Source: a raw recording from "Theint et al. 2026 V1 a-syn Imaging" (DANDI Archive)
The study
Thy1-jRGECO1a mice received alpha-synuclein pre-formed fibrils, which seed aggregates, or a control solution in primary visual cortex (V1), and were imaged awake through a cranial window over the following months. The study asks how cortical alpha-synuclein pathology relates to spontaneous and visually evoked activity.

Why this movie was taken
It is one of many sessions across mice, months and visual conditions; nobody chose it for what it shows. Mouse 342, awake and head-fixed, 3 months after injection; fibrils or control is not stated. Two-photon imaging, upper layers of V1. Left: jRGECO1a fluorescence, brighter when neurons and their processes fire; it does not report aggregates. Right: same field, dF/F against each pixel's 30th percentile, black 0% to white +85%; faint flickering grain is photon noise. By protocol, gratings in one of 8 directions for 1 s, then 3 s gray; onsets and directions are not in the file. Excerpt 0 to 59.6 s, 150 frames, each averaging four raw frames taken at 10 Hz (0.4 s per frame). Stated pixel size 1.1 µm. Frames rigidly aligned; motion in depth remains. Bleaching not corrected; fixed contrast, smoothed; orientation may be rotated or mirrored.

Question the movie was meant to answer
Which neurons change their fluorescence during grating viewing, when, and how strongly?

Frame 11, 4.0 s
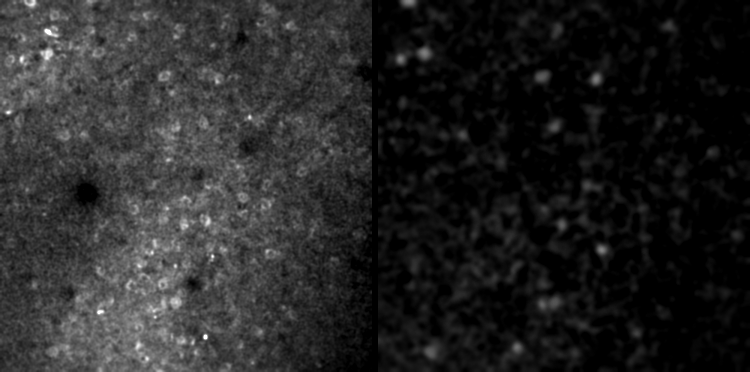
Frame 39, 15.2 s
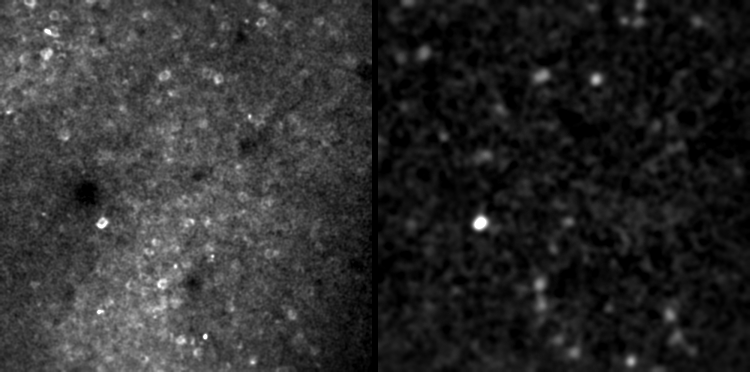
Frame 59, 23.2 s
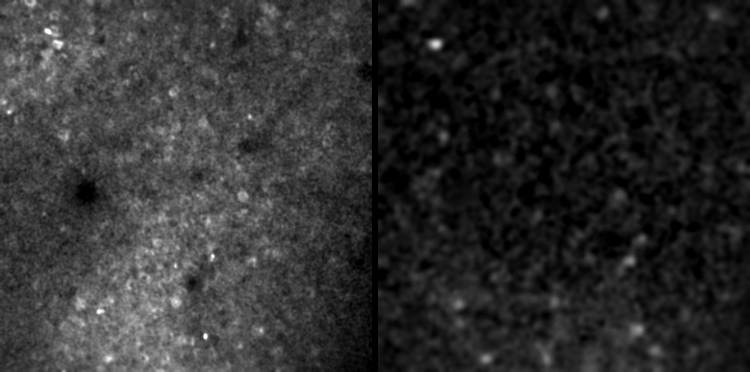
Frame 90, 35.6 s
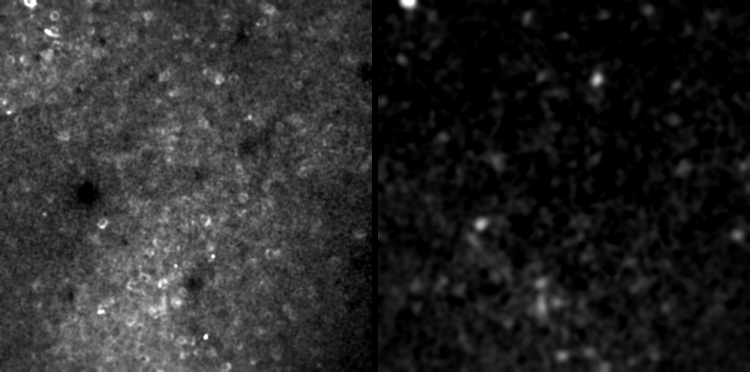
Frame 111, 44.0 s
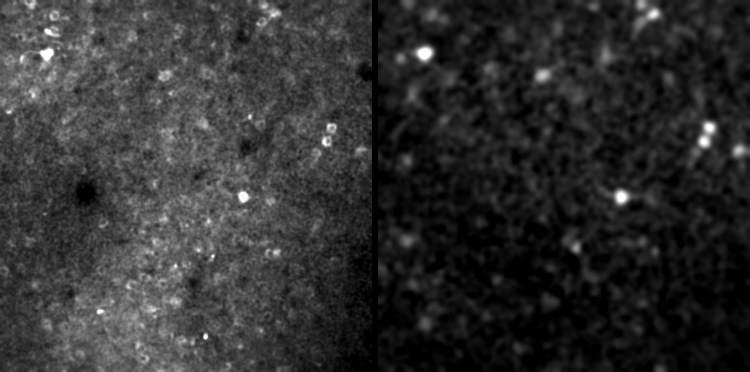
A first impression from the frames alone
Neuron-by-neuron population pattern returns after 32 s, revealing a fixed eight-grating order without any stimulus log. Seen: the same somata light at 3.2 and 35.2-35.6 s, 15.2 and 47.6 s, 19.2 and 51.2 s, and 23.6 and 55.6 s. The notes give a mean correlation of 0.70 at this spacing, against about 0.2 at most others. Protocol: eight gratings of 4 s make 32 s. Inference: selective visual drive in a fixed order. This gives a way to label stimulus position in a file with no onsets.

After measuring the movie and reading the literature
Grating directions appear to repeat in fixed order
In this mouse's visual cortex a similar set of neurons lights up again every 32 seconds, which is what eight 4-second grating trials shown in the same order each round would produce, so repeats of a trial can be matched in the movie although the stimulus log is missing.

First, what could not be tested: there is no stimulus log and no full session, and each clip holds fewer than two cycles. The fixed order is therefore inferred. After removing the response common to all trials, 32.0 s stays the top delay only in the main movie; two others peak at 32.4 s and two, mice 307 and 271, lose the 32 s maximum.

Neurons in mouse V1 prefer particular grating directions. If eight gratings, each taking 4 s with its gray gap, are cycled in the same order, the same cells should fire every 32 s. The main movie shows this. Correlating the images with themselves at every delay gives peaks every 4.0 s, the tallest at 32.0 s. All seven frame pairs tested exceed other trials at the same phase, and the same spots are seen relighting. The best match of a trial is the one eight trials away in 14 of 14 cases, with p=0.0002 after allowing for choice of phase. About a sixth of active spots, 25 of 150, repeat individually; most do not.

Focus similarity and overall brightness also repeat at 32 s, so motion in depth is a fair worry. In the main movie the pattern survives removing both, with 13 of 14 partners kept. Averaging or excerpting could not create it: the raw panel shows it too, and the black-screen movie, processed identically, has no 4 s comb.

It repeats. All four other grating movies peak at exactly 32.0 s, and in all five grating movies eight trials is the best of delays one to twelve. The effect is strong in mouse 342 at both ages and in mouse 328, moderate in 271 and weak in 307. The single black-screen movie gives p=0.13; after cleaning it gives p=0.009, resting partly on one trial pair, so as a negative control it is good but not perfect.

The best explanation is ordinary: selective visual responses to gratings in a fixed block order, about 93% likely. Reshuffled blocks would match consecutively once in 40,320.

This labels repeats, not directions. An apparent shared order across mice fell to chance in a test restricted to trials three to five apart. The record gives timing but not order, and the preprint was not readable. The nearest paper opened, PMC8397766, presented 12 directions in order to awake mice and found stable V1 responses. What remains is a practical note for reusing these files, with a warning that direction and sequence position may be confounded.

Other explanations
(1) Random order with chance matches: about 0.02. Lag 8 is the top lag in 5 of 5 grating movies, and 14 of 14 partners match in the main one.
(2) Stimulus-locked motion, focus change or common brightening as the main cause: about 0.03. Focus and brightness repeat at 32 s in the main movie (0.40, 0.41), but regressing them out leaves 13 of 14 partners. In 307 and 271 this rival is less firmly excluded, because the frame-level 32 s maximum goes when the 4 s average is removed. Depth motion was only approximated by image similarity.
(3) Intrinsic 32 s rhythm or learned sequence replay: about 0.02. The peak sits at 8 x 4 s in four mice and is not clear in the black-screen movie, which is from a different month and so not a same-day control.
(4) Processing: repeated frames, averaging, excerpting, baseline or smoothing: below 0.01. Consecutive frames always differ (minimum 9.4 grey levels); frames 32 s apart correlate only 0.55-0.69. Averaging four raw frames makes 4 s exactly ten frames but cannot create cell patterns 80 frames apart; the black-screen movie had the same processing; the peak is also in the raw panel, which has no dF/F baseline. Excerpting limits the claim to under two cycles per clip.

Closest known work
Nearest, PMC8397766 (opened): awake mouse V1 two-photon imaging, 8 repeats of 12 grating directions 'presented in order' for 2 s with 4 s gray, and stable grating responses across sessions. Same: fixed cyclic gratings and repeatable cell responses. Differs: GCaMP6s, 12 directions, order known from the protocol. What is left as new is only that a fixed order can be inferred from these unlabelled files.
PMC6136155 (opened): correlates population responses between two stimulus repeats in mouse V1 as a quality measure. Differs: labels known, order randomised.
PMC6448874 (opened): 8 directions in V1, random order in each repetition, the design our data argue against here.
PMC10849505 (abstract only): multi-day sequence learning in V1 L2/3; related risk, not tested here.
PMC11706777, Rastermap (abstract only): unsupervised discovery of activity patterns.

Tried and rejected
One common order across mice: trial-similarity matrices matched at first (7 of 10 movie pairs p below 0.05). The trials-3-to-5-apart test, which leaves out adjacent and near-adjacent trials, gave a joint match at chance (mean r 0.372, null 0.377, p=0.51; 1 of 10 pairs below 0.05), so it was dropped. This does not show that the orders differ.
Direction identity: in the main movie similar positions lie 3 or 5 trials apart (12 s and 20 s peaks), not 4 as an orderly 45-degree rotation would suggest if opposite directions drive the same cells. Not consistent across movies (342 at 1 month has a 16 s peak), so not decoded.
Common onset from recording start: estimated onsets fall at different phases of the 40-raw-frame cycle; no common offset found.
The trial-test p-values of checks did not include the choice of phase; a check replaces them.
A check failed for memory and was rerun as; a check was empty. A check's black-screen comparisons were undefined and are not used.

